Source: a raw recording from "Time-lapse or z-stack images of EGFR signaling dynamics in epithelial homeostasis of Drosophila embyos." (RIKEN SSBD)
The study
The authors ask how EGFR-ERK signalling and contact with the vitelline membrane bear on epithelial integrity in embryos from about stage 10-12 onward. The collection includes control and zygotic Egfr[f24] mutant embryos, intact or laser-wounded, cultured mutant tissue fragments, and embryos with an ERK FRET sensor.

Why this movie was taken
It is a whole-embryo ventral view of a living Egfr[f24] mutant, with a matching control movie in the set. No wounding is mentioned for this file. Head is to the left (inferred). Starting stage was not recorded (about stage 10-11, inferred). Single panel, grey: Par6-GFP, marking apical epithelial cell junctions, the only channel recorded. Smooth surface haze is probably vitelline membrane autofluorescence (inferred). Each frame is a maximum projection of 27 planes 1 µm apart, so depth is lost; 0.75 µm/pixel. There are 72 frames, one every 5 min, 0 to 355 min; time zero is the first frame, not a developmental stage. Three wholly black frames are missing files. The focus range was shifted during recording, so some changes in brightness or visible depth may be optical. Light smoothing, fixed contrast, gamma 0.7, no bleaching or drift correction.

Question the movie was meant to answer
How do the organisation and integrity of the ventral epithelium in an Egfr mutant embryo compare with control over about six hours?

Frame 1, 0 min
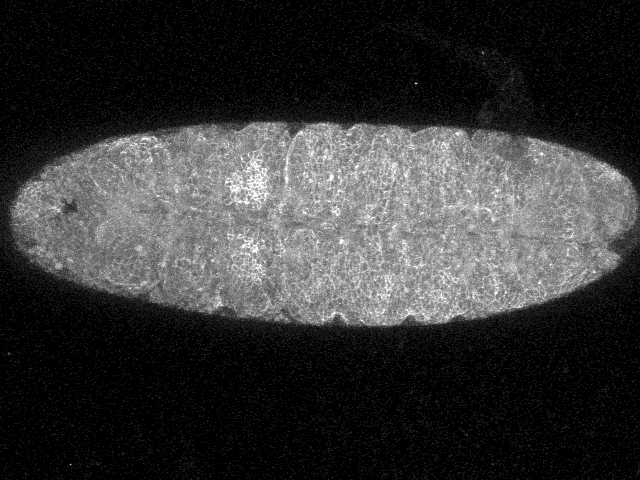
The ventral ectoderm of this Egfr mutant embryo is still a continuous, segmented epithelium, but its midline is already abnormal. Par6 sits with aPKC at the apical cell margins, so Par6-GFP outlines the cells wherever polarity and junctions are in place, and a fine mesh of outlines covers most of the ventral surface. In the matching control, a thin Par6-rich line of cells marks the ventral midline; here there is only a faint dark furrow. Regular notches along both flanks, with one sharp curved fold behind the head region, show that segmental grooves are forming.

The paired patches of small, strongly outlined cells are most likely the salivary gland placodes, whose crowded, constricting apices would concentrate Par6. Their centres lie only about 54 µm apart, against 70-80 µm in the control. In other work, EGF from the ventral midline sets aside the duct cells between the placodes (PMC12043239), so the narrow gap probably reflects lost ventral midline fates. Placode constriction begins in early stage 11 (PMC8612734), which fits this embryo. The dark gap near the anterior tip may be the stomodeum or a local break.

EGFR signalling also keeps the death gene hid off in the epidermis, and EGFR-null embryos begin widespread cell death at about stage 11 (PMC6231689). The sheet is therefore near the moment when loss should tell. So far I see no widespread tearing, but one projected frame cannot exclude subtle defects.

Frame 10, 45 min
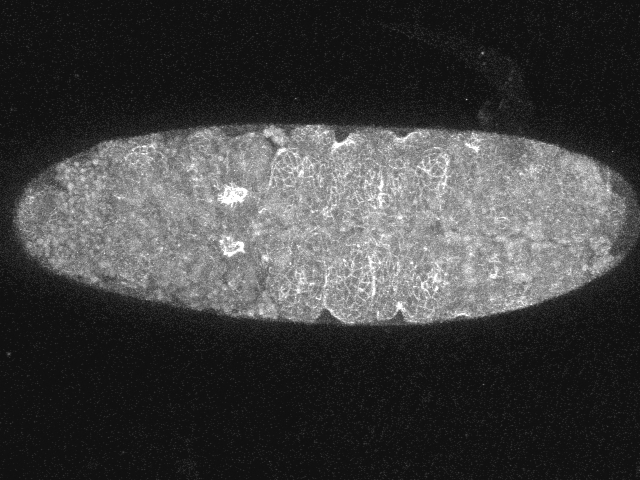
The mutant's ventral ectoderm is losing its continuous apical network, starting in the head, while the salivary placodes keep contracting. Rounded, grainy cells appear on the head by 10-20 min and cover much of its surface by 45 min, which suggests that cells there have lost polarity and junctions, rather than simply left focus. A small clump of similar cells lies beside the cleft at the posterior tip from about 10 min, so the head is not the only early site. By 45 min clear outlines persist mainly as paired lateral patches in mid-trunk segments, where many outlines look larger, as if those cells are spreading or being stretched. The fading along the midline and posterior is less certain, because a focus shift could dim a mesh that is still there.

The placodes shrink steadily to compact, intensely Par6-rich clusters, and their centres close from about 54 to 39 µm apart by 40 min. Apical constriction and the start of invagination fit this, and EGFR mutants are known to internalise salivary glands even though they make no duct (PMC12043239). Collapse of placodes detached from failing neighbours could add to it. Segmental grooves sharpen, so some junctional tissue still folds. Reduced EGFR-ERK survival signalling probably underlies the breakdown, but death itself is not labelled.

The anterior gap is gone by 10 min, making my stomodeum reading less certain.

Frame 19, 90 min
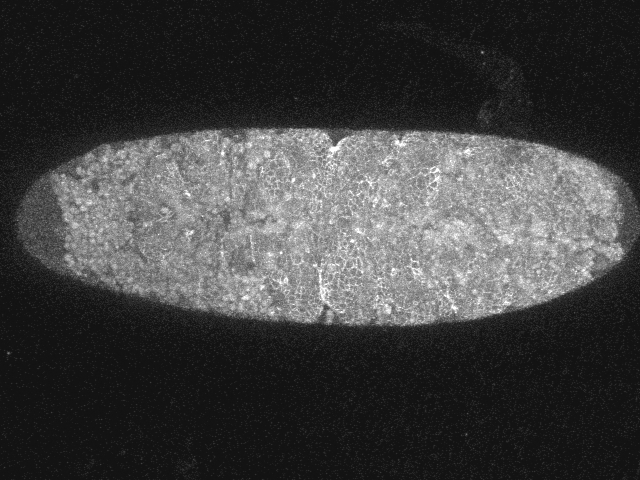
The head tissue is now shrinking back from the front of the egg as more of the ectoderm breaks up into rounded cells. A Par6-outlined patch at the anterior tip still holds its mesh at 60 min, becomes a small remnant by 75 min, and is gone from view by 90 min. The clear space there under the vitelline membrane widens by about 25 µm from 45 to 90 min, and a narrower, steadier clear crescent lies beyond the posterior tip. Loss of a coherent, adherent sheet could let internal tension pull the head inward. Normal head morphogenesis is an unlikely cause, since the control head keeps filling the front of the egg throughout.

Behind it, paired epithelial islands shrink to sparse bright fragments, while rounded cells spread along the anterior flanks. The salivary clusters largely disappear between 50 and 60 min, while nearby trunk outlines remain sharp. This favours their sinking inward over a simple focus change, although disintegration remains possible.

Mid-trunk cells keep patchy Par6 junctions, so polarity persists there longest. Several segmental notches flatten; one pair stays deep, suggesting that folding force or tissue continuity is failing unevenly.

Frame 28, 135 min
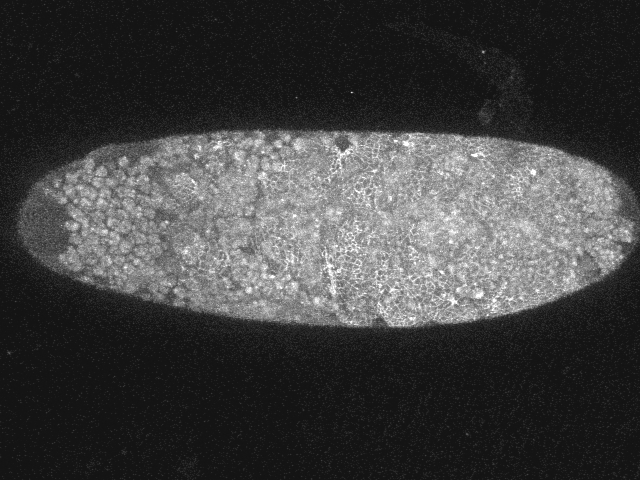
Head tissue continues to break up into separate cells, while polarised epithelium survives as islands and as a larger mid-trunk sheet. The rounded cells become more distinct and loosely packed, with dark spaces between them, and they spread back along both anterior flanks. The posterior tip, which held only a small clump of such cells earlier, is more broadly grainy by 135 min, and the clear crescent beyond it largely closes. This fits progressive loss of adhesion. Some of the larger, grainy bodies could be macrophages filled with dead cells, but neither death nor cell type is labelled.

Beside the head midline, a ragged Par6-positive fragment gathers by 120 min into a compact, rounded island with one bright edge, and a looser meshed patch faces it across the midline by about 130 min. Junctional tension probably contracts such pieces once their neighbours let go. A midline cavity behind the rounded cells is clear from about 100 to 120 min, then becomes indistinct; it could be the stomodeum or a local gap.

Trunk outlines persist, and a fine mesh becomes clearer along one posterior flank, so trunk junctions are not being lost steadily, though focus may contribute. The deep flank notch narrows into a small pit by 135 min.

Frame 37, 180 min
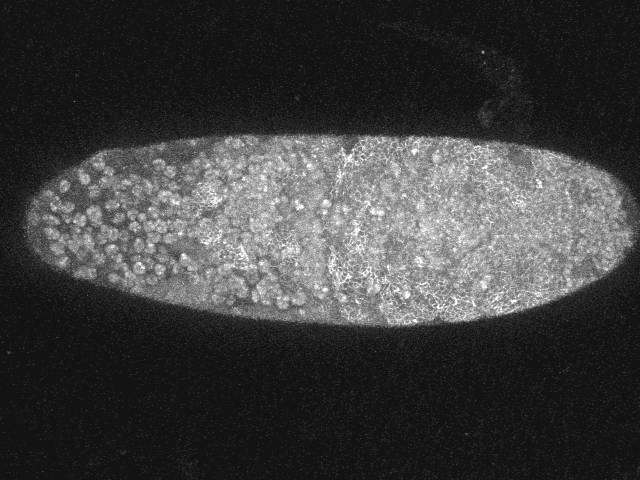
The head is now mostly a population of loose cells, and little epithelium remains there. Rounded bodies spread forward into the formerly clear anterior space, most noticeably between 140 and 150 min, and dark, probably fluid-filled gaps open among them. My idea of inward pulling therefore explains only part of the earlier clearing, since cells can refill that space. By 180 min the bodies look fewer and lobed, and their typical diameter has grown from about 5 to 7 µm. Macrophages filled with vacuoles of engulfed dead cells could look like this (such vacuoles are described in PMC8060507), but so would clumped or swollen detached cells, and a junction marker cannot tell them apart.

Par6 still outlines small, bright cells in the head islands. One island stays compact, while its partner across the midline breaks into separate pieces by 180 min. Surviving junctions probably contract each patch, and weak links between patches give way.

The mid-trunk sheet persists, and its mesh remains visible along the posterior flanks. The flank pit is hidden only briefly at 140 min; from 150 min it is again an open notch with a Par6-rich apex, and a bright seam runs from it toward the midline by 180 min. This is probably a persistent fold or a contracted tissue edge, not a closing wound.

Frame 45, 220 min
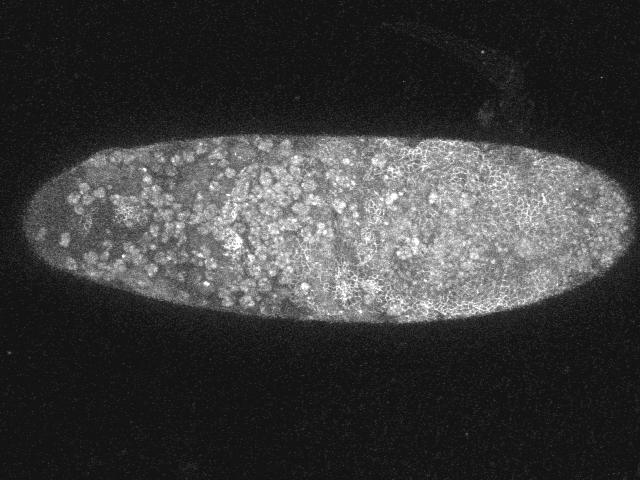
The breakdown is advancing from the head into the trunk, and the surviving epithelium is pulling into smaller, tighter pieces. Rounded cells now crowd the region behind the head and appear among the mid-trunk junctions, while the anterior tip thins out, mostly after 195 min. Along one flank, the front edge of the trunk sheet retreats toward the posterior and its Par6-rich seam disappears. On the other flank, bright knots form with outlines radiating around them, as if local contraction is drawing in weakly attached neighbours.

The head islands round up by 195-205 min, briefly joined by a thin Par6-positive strand, probably a stretched junctional remnant. One then elongates while the other stays compact, so the broken partner at 180 min was regathering, not simply dissolving. A new meshed patch appears farther forward at 215-220 min; it may be deeper foregut epithelium now exposed, or a drifting fragment.

Posterior trunk cells still have continuous, even clearer outlines, though focus may help.

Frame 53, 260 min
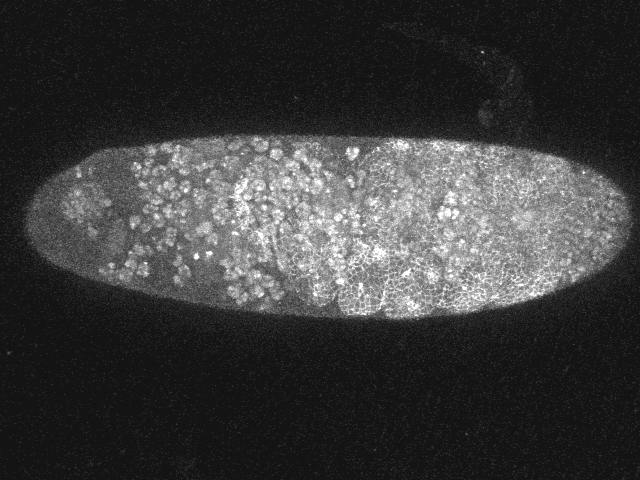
The surviving trunk epithelium is separating from the loose head tissue as a more coherent, bounded sheet. Its front margin rounds up on one flank, with a clear cleft ahead of it by 255 min. On the opposite flank, the knots seen at 220 min give way to bulging lobes with continuous Par6 outlines, divided by deep clefts by 255-260 min. I overstated trunk breakdown there: those cells still hold junctions and shape a sheet. The clefts could be segmental grooves, or retracting free edges where the epithelium has split.

Anterior to this, rounded bodies stay separate and lobed but no longer grow, which fits detached cells, small clumps of them, or macrophages that have already engulfed.

A straight Par6-rich line along the head midline is faint at 235 min, clear at 240 min, weaker at 245 and gone by 250. It links the anterior meshed patch to the islands, near where a shorter strand lay at 195-205 min, so it may be the apical lumen of foregut seen edge-on, or a stretched strand that broke or left focus. A grainy cluster near the anterior tip, visible from 255 min, may be deeper tissue exposed or a loose fragment.

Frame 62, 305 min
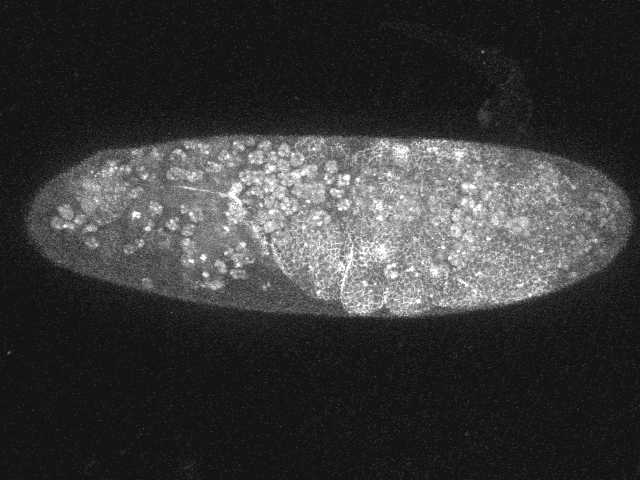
The trunk epithelium now ends in a clean front margin, supporting a real separation from the disintegrated head. Rounded bodies still overlie this margin at 270-275 min. By 290 min they have largely left the flank ahead of it, exposing a smooth Par6-lined edge and a nearly empty space. Junctional tension could straighten such a free edge, as actomyosin cables do at other epithelial margins, though myosin is not labelled here and a fold would look similar. Behind it, fine cell outlines remain continuous and a Par6-rich cleft sharpens, so polarity and tissue shaping persist. Large lobed bodies collect near the posterior midline, perhaps macrophages, while the mesh beneath stays patchily visible.

The head midline line reappears by 290 min, still joined to the compact island, so its earlier disappearance need not mean breakage. A persistent foregut lumen moving in and out of view is now more likely than a snapped strand, but a taut junctional thread remains possible.

The anterior cluster becomes a smooth-rimmed ball at 270-300 min, probably a cohesive tissue fragment rounding up, then blurs by 305 min.

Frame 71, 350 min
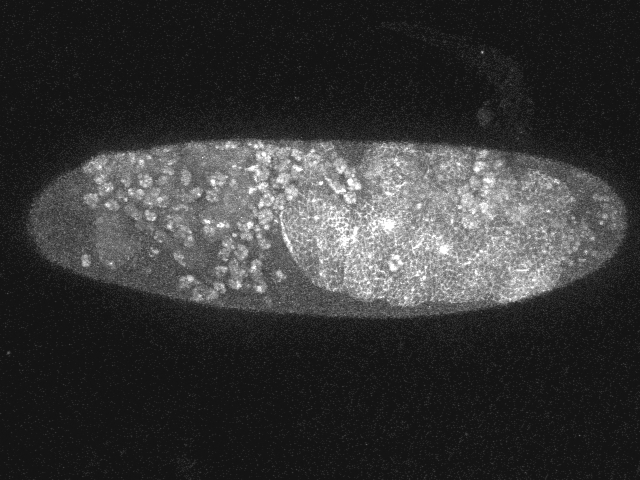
The surviving trunk epithelium is becoming a smoother, more compact body that rocks as a unit inside the eggshell. Three bright landmarks in the sheet move together toward the opposite flank by about 17 µm by 325 min, swing back about 7 µm by 335 min, and end about 18 µm from their start at 350 min. Meanwhile the dark space between the front lobes and the vitelline membrane on the flank they leave widens from about 3 to 14 µm. Rolling of a weakly anchored tissue is probable, since the swing reverses, though contraction or peeling from the membrane could contribute to the wider space. The Par6-rich cleft stays sharp to 330 min, shortens by 345 min, and is only a diffuse bright patch at 350 min as the lobes flatten; either the fold is relaxing or it is turning out of view. Continuous outlines show that junctions and polarity persist.

A rosette-like body over the trunk shifts much less than the landmarks, suggesting it is not fixed to the sheet. Rounded bodies also refill part of the space ahead of the front margin, so its clearing at 290 min was temporary. Drift or macrophage migration could move them.

The head midline line disappears by 320 min and the compact island breaks into bright fragments. Rolling could hide a foregut lumen, so its loss does not settle that identity.

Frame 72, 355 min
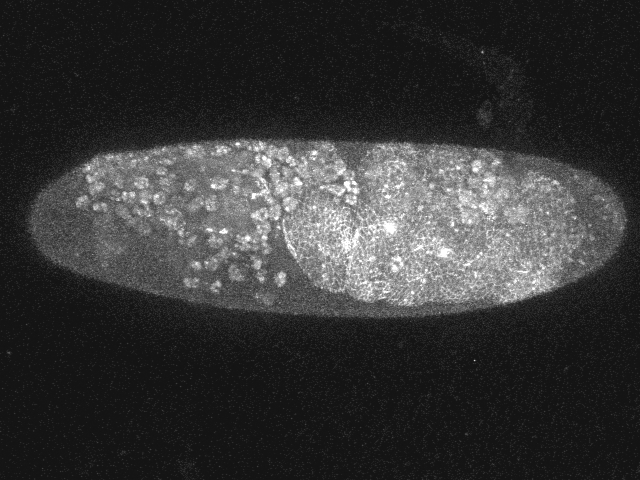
The fold in the surviving trunk epithelium is back in view, and its junctions hold across it. A short Par6-rich cleft sharpens behind the front margin where there was a diffuse bright patch five minutes before, and the free flank edge is notched at its end, setting off a rounded anterior lobe. The same cleft was blurred only in the previous frame, and the whole sheet has swung back by about 2-3 µm, so a persistent fold turning or refocusing into view is more likely than new infolding; a small local contraction or buckling remains possible. Cell outlines remain continuous on both sides, so this looks like folding rather than tearing.

The rounded bodies in the head shift relative to one another, consistent with drift or macrophage movement. A thin Par6-positive strand appears just ahead of the trunk, probably a junctional remnant or foregut edge coming into view.

The movie ends with the anterior ectoderm lost and much of the visible trunk still polarised. The control, imaged the same way, shows no such loss: its head stays covered and no rounded cells accumulate. The breakdown therefore goes with the mutant, but EGFR loss does not abolish epithelial integrity uniformly, and one embryo of each kind cannot show how typical the pattern is.

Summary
Par6-rich apical junctions let epithelial cells share tension, fold and stay joined. This mutant ectoderm begins continuous and segmented, but without the control's Par6-rich ventral midline and with probable salivary placodes lying too close together (0 min). By 45 min the placodes contract while rounded cells spread over the head and the Par6 network fades there; the placodes leave view by 60 min, probably by invaginating. By 90 min rounded cells replace most head epithelium, leaving islands there and patchy junctions in the trunk. Loss of adhesion, probably with cell death, lets the tissue fragment, and surviving islands contract and round up. By 180–220 min loose, lobed bodies fill the head and reach the anterior trunk. From 255 min the surviving trunk forms a bounded sheet, and by 290–305 min a smooth front margin faces a nearly empty space. The sheet then rocks inside the eggshell, ending about 18 µm from its 305 min position at 350 min, with a fold that blurs at 350 min and is visible again at 355 min. Breakdown is therefore regional: anterior tissue disperses while much of the visible trunk keeps polarity and cohesion.

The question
With the control movie beside it, the comparison is clear in outline. The control keeps a continuous epithelium, contracts its placodes into narrow slits, forms regular segmental grooves and reshapes its head, with no rounded cells and no clear space opening at the front. The mutant starts continuous (0 min), loses its head epithelium (45–90 min), becomes loose cells anteriorly with a patchy but polarised trunk (220 min), and ends with a coherent, bounded, folded trunk sheet (305, 355 min). Integrity thus fails severely but unevenly. The control starts somewhat younger, so times should be compared by placode stage, not by minute. Ventral outlines also dim in the control without breakdown, so early midline and posterior fading in the mutant is weak evidence; the rounded cells, later separation and empty space are firmer. In other work EGFR-null embryos begin widespread epidermal cell death at about stage 11 (PMC6231689), which fits the timing. One embryo of each kind cannot show how typical this is, or whether death, lost adhesion or vitelline detachment came first.

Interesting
1. The trunk mesh is patchy at 90–220 min but nearly continuous at 305–355 min. Survivors may be closing ranks and resealing, loose cells lying over the sheet may be moving away, or rolling may bring intact lateral epithelium into view. The front mesh appears within about 10 min as covering bodies leave (275–285 min), which favours uncovering there. Confidence is low. Photoconverting ventral cells and tracking them with a membrane marker would separate these.

2. Head epithelium fails hours before most of the trunk, although a small clump of rounded cells is present at the posterior tip from about 10 min. Regional differences in survival signalling, maternal EGFR or mechanical load could explain this. The order is fairly certain, the cause unknown. Combine an ERK sensor and a caspase reporter in mutants and controls, then block apoptosis; cutting the tissue would test tension.

3. Rounded bodies grow from about 5 to 7 µm across and become lobed between 135 and 180 min, then stop growing, and some gather over the trunk by 305 min. They may be macrophages loaded with dead cells, whose clearance could help expose the smooth margin, or clumps of detached cells. Confidence is low for both identity and role, because nothing here labels either. Label macrophages and dying cells, then ablate macrophages.

